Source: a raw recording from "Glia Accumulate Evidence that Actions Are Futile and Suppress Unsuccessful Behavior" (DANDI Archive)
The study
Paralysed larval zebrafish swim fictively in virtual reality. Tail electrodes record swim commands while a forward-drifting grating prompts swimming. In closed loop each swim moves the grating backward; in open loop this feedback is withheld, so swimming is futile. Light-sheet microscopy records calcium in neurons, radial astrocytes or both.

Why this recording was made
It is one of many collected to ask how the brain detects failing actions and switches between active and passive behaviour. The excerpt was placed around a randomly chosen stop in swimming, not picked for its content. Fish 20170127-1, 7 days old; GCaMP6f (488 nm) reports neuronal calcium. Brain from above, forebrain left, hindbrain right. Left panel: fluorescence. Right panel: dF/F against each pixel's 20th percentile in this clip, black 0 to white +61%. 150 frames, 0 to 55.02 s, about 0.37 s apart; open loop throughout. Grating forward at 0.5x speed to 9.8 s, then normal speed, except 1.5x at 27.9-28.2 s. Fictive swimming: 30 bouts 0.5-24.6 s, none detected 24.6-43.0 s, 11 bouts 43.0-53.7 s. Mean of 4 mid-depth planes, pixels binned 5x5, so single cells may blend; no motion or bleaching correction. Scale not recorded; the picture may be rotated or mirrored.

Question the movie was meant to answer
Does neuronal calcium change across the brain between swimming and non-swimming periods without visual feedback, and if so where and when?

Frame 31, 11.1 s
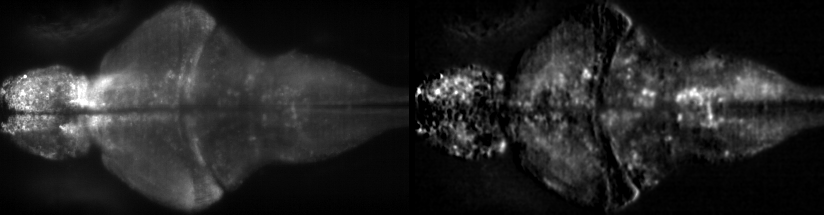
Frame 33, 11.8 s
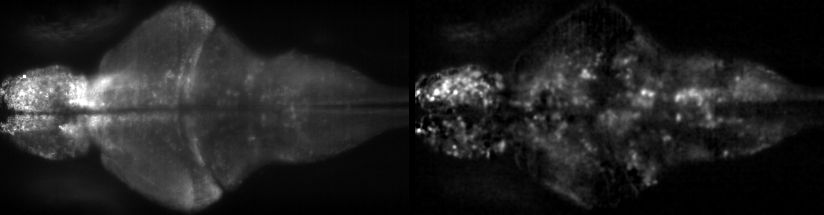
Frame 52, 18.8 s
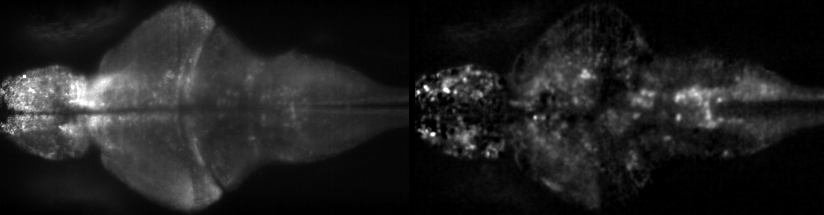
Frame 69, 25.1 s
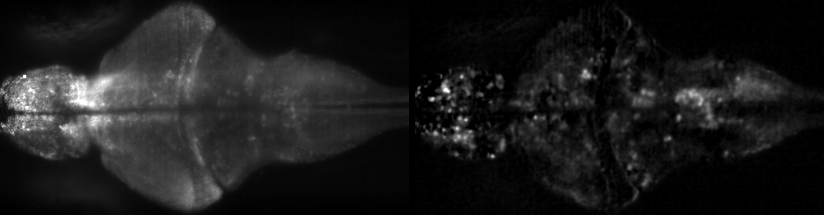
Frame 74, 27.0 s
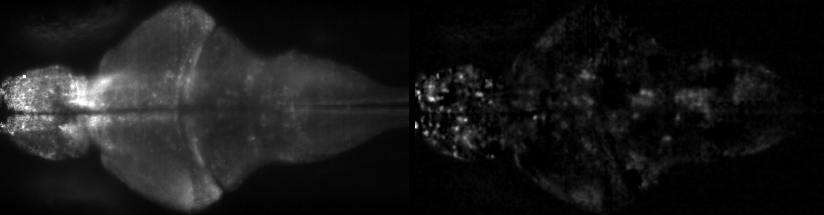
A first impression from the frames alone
A forward hindbrain group runs down over about 12 s before the stop while bout-linked regions do not. Seen: from about 13 s the group loses roughly two-fifths of its signal by 25 s, with little bout pulsing, while the band and cluster keep pulsing. In the close-up, two compact bright cells lose much of their lead over the softer patch beside them, which changes less, so the decline is probably cell-specific rather than general bleaching. Inference: these cells may carry motivational or sustained swim drive whose loss precedes passivity. They may equally be relaxing from an earlier peak at 4.4 s.

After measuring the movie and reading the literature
Forward hindbrain cells fade before swimming stops
In one zebrafish larva a small one-sided hindbrain group dimmed by about a third over 11 s before swimming stopped, but across four fish such a fade came before only two of five stops, and in the first fish the same cells also faded once while swimming went on, so it is not shown to be a signal of giving up.

The first reader saw a forward hindbrain group lose about two-fifths of its signal before this larva stopped swimming. The decline is real, in one stop: the two compact cells lose 40% and 32% between about 13.5 and 23.5 s, while the bout-pulsing band loses 8-15% and the caudal hindbrain stays within 4%. In-plane movement is tiny, and active hindbrain pixels lose a median 11%, so uniform bleaching does not explain it. Averaging four planes could blend cells or hide a depth shift. Because the clip was placed around a stop, any slow drift in it will seem to lead to that stop.

Two parts of the description fail. Half of the neighbouring patch falls as much as the cells, and a patch across the midline falls more. Nor is it a steady run-down: the cells drop by a third between 4.5 and 8 s while swimming goes on, sit level, then sink again.

The test the idea needs is whether the fade precedes other stops. It does in 2 of 5 stops examined in four fish. In rec_15986373 it does so while motor activity and the opposite side rise; in rec_15986370 and rec_15986368 forward units rise before their stops. Matching between fish is by eye, and rec_15986370 has no clear counterpart. A proper stop-triggered average needs the full recordings.

The group is slow: it takes 4.6-4.9 s to halve after swimming ends, against about 1 s in the caudal hindbrain. A leaky sum of recent motor activity reproduces its early peak, but only 25-50% of the slope before the stop, depending on the model. The same kind of model explains the fade in rec_15986368 and fails in rec_15986373. Surrogates with the signal's own autocorrelation give P from 0.034 to 0.093.

One-sidedness, position and timescale resemble the known turning and gaze circuit of the anterior hindbrain. Evidence against that identity must be stated. Its hallmark, alternation between sides, shows in 1 of 3 fish. In the main clip both sides fall together, with a partial correlation of +0.59. Turn direction and eye position are unavailable, so identity and cause are untested.

The source paper's text could not be opened; its abstract concerns noradrenergic neurons and astrocytes. I judge this most likely a slow hindbrain state that partly follows swimming, or a simple leaky trace of it. A motivational signal that fails before the stop is not excluded, but the counts give it little support.

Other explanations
1. Leaky readout of recent swim drive alone (about 35%). FOR: a single leak near 4 s fits the main trace in-sample (R2 0.96-0.97) and reproduces the 4-6 s peak; it accounts for rec_15986368 (R2 0.85). AGAINST: predicts -0.5 to -0.9 %/s before the main stop against -1.7 to -2.2; fails in rec_15986373 (R2 0.29, wrong sign). Caveat: the drive proxy is itself calcium, so true bout power could close the gap.
2. Loss of motivational drive leading to the stop (about 7%). FOR: timing in 2 of 5 stops; the unexplained slope; no antiphase in the main clip. AGAINST: 3 of 5 stops without a decline; an equal fall without a stop; level still 0.33-0.36 at the stop; in rec_15986373 motor activity rises during the fade.
3. Adaptation to the grating speed step at 9.8 s (about 5%). FOR: the fall begins about 4 s after the step. AGAINST: signal reaches zero while the grating still drifts. Not separable with one clip.
4. Local depth movement or plane-averaging effect (about 4%). In-plane drift is small, but depth shift is not measurable from a four-plane mean. AGAINST: adjacent band and rostral half-patch stay nearly flat. Uniform bleaching is excluded.
The remainder (about 4%) is unlisted causes.
Cell-specific decline as first written: rejected.

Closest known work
Nearest: PMC4841782 (opened, passages read): ARTR in rhombomeres 2-3, ipsilateral to turns, decaying over 5-10 s. Same: one-sided, near-midline anterior hindbrain, slow decay. Differs: spontaneous swimming, no futility or stops; turn tuning untested here.
PMC5608914 (opened): rostral hindbrain oscillator, period about 20 s, antiphase sides. Same: slow lateralised waxing and waning, as in rec_15986373. Differs: antiphase is absent in the main clip.
PMC10171858 (opened): ARTR persistence of about 10 s. Same timescale; spontaneous and light-driven.
PMC10166860 (opened): rhombomere-1 heading network, stable over many seconds. Differs: needs anticorrelated partners, not found here.
PMC12889612 (opened): futility-induced disengaged state, leakier integration, ramps before swimming; concerns activity after futility.
PMC12265949 (opened): futility raises vigour, then L-MO activity suppresses swimming; an inhibitory rise, not loss of a forward group.
PMC6134141 (opened): medial hindbrain cluster tightly locked to swimming; unlike this slow group.
Left as new: only the pairing of such a slow fade with one stop in open loop.

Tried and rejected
Uniform bleaching and in-plane drift: excluded. Cell-specificity: rejected. Antiphase with the mirror side: absent in the main clip; the measure of levels does find the visible handover in rec_15986373, though its partial correlation is positive. Motor models: partial in main, sufficient in rec_15986368, failing in rec_15986373. Surrogate trend test: P 0.034-0.093. Slope maps in other fish masked out the dim anterior hindbrain and were replaced by peak traces. rec_15986378: no matching group identified. My earlier statement that the other two fish faded with no following stop was wrong for rec_15986373, where a stop follows, and is withdrawn.

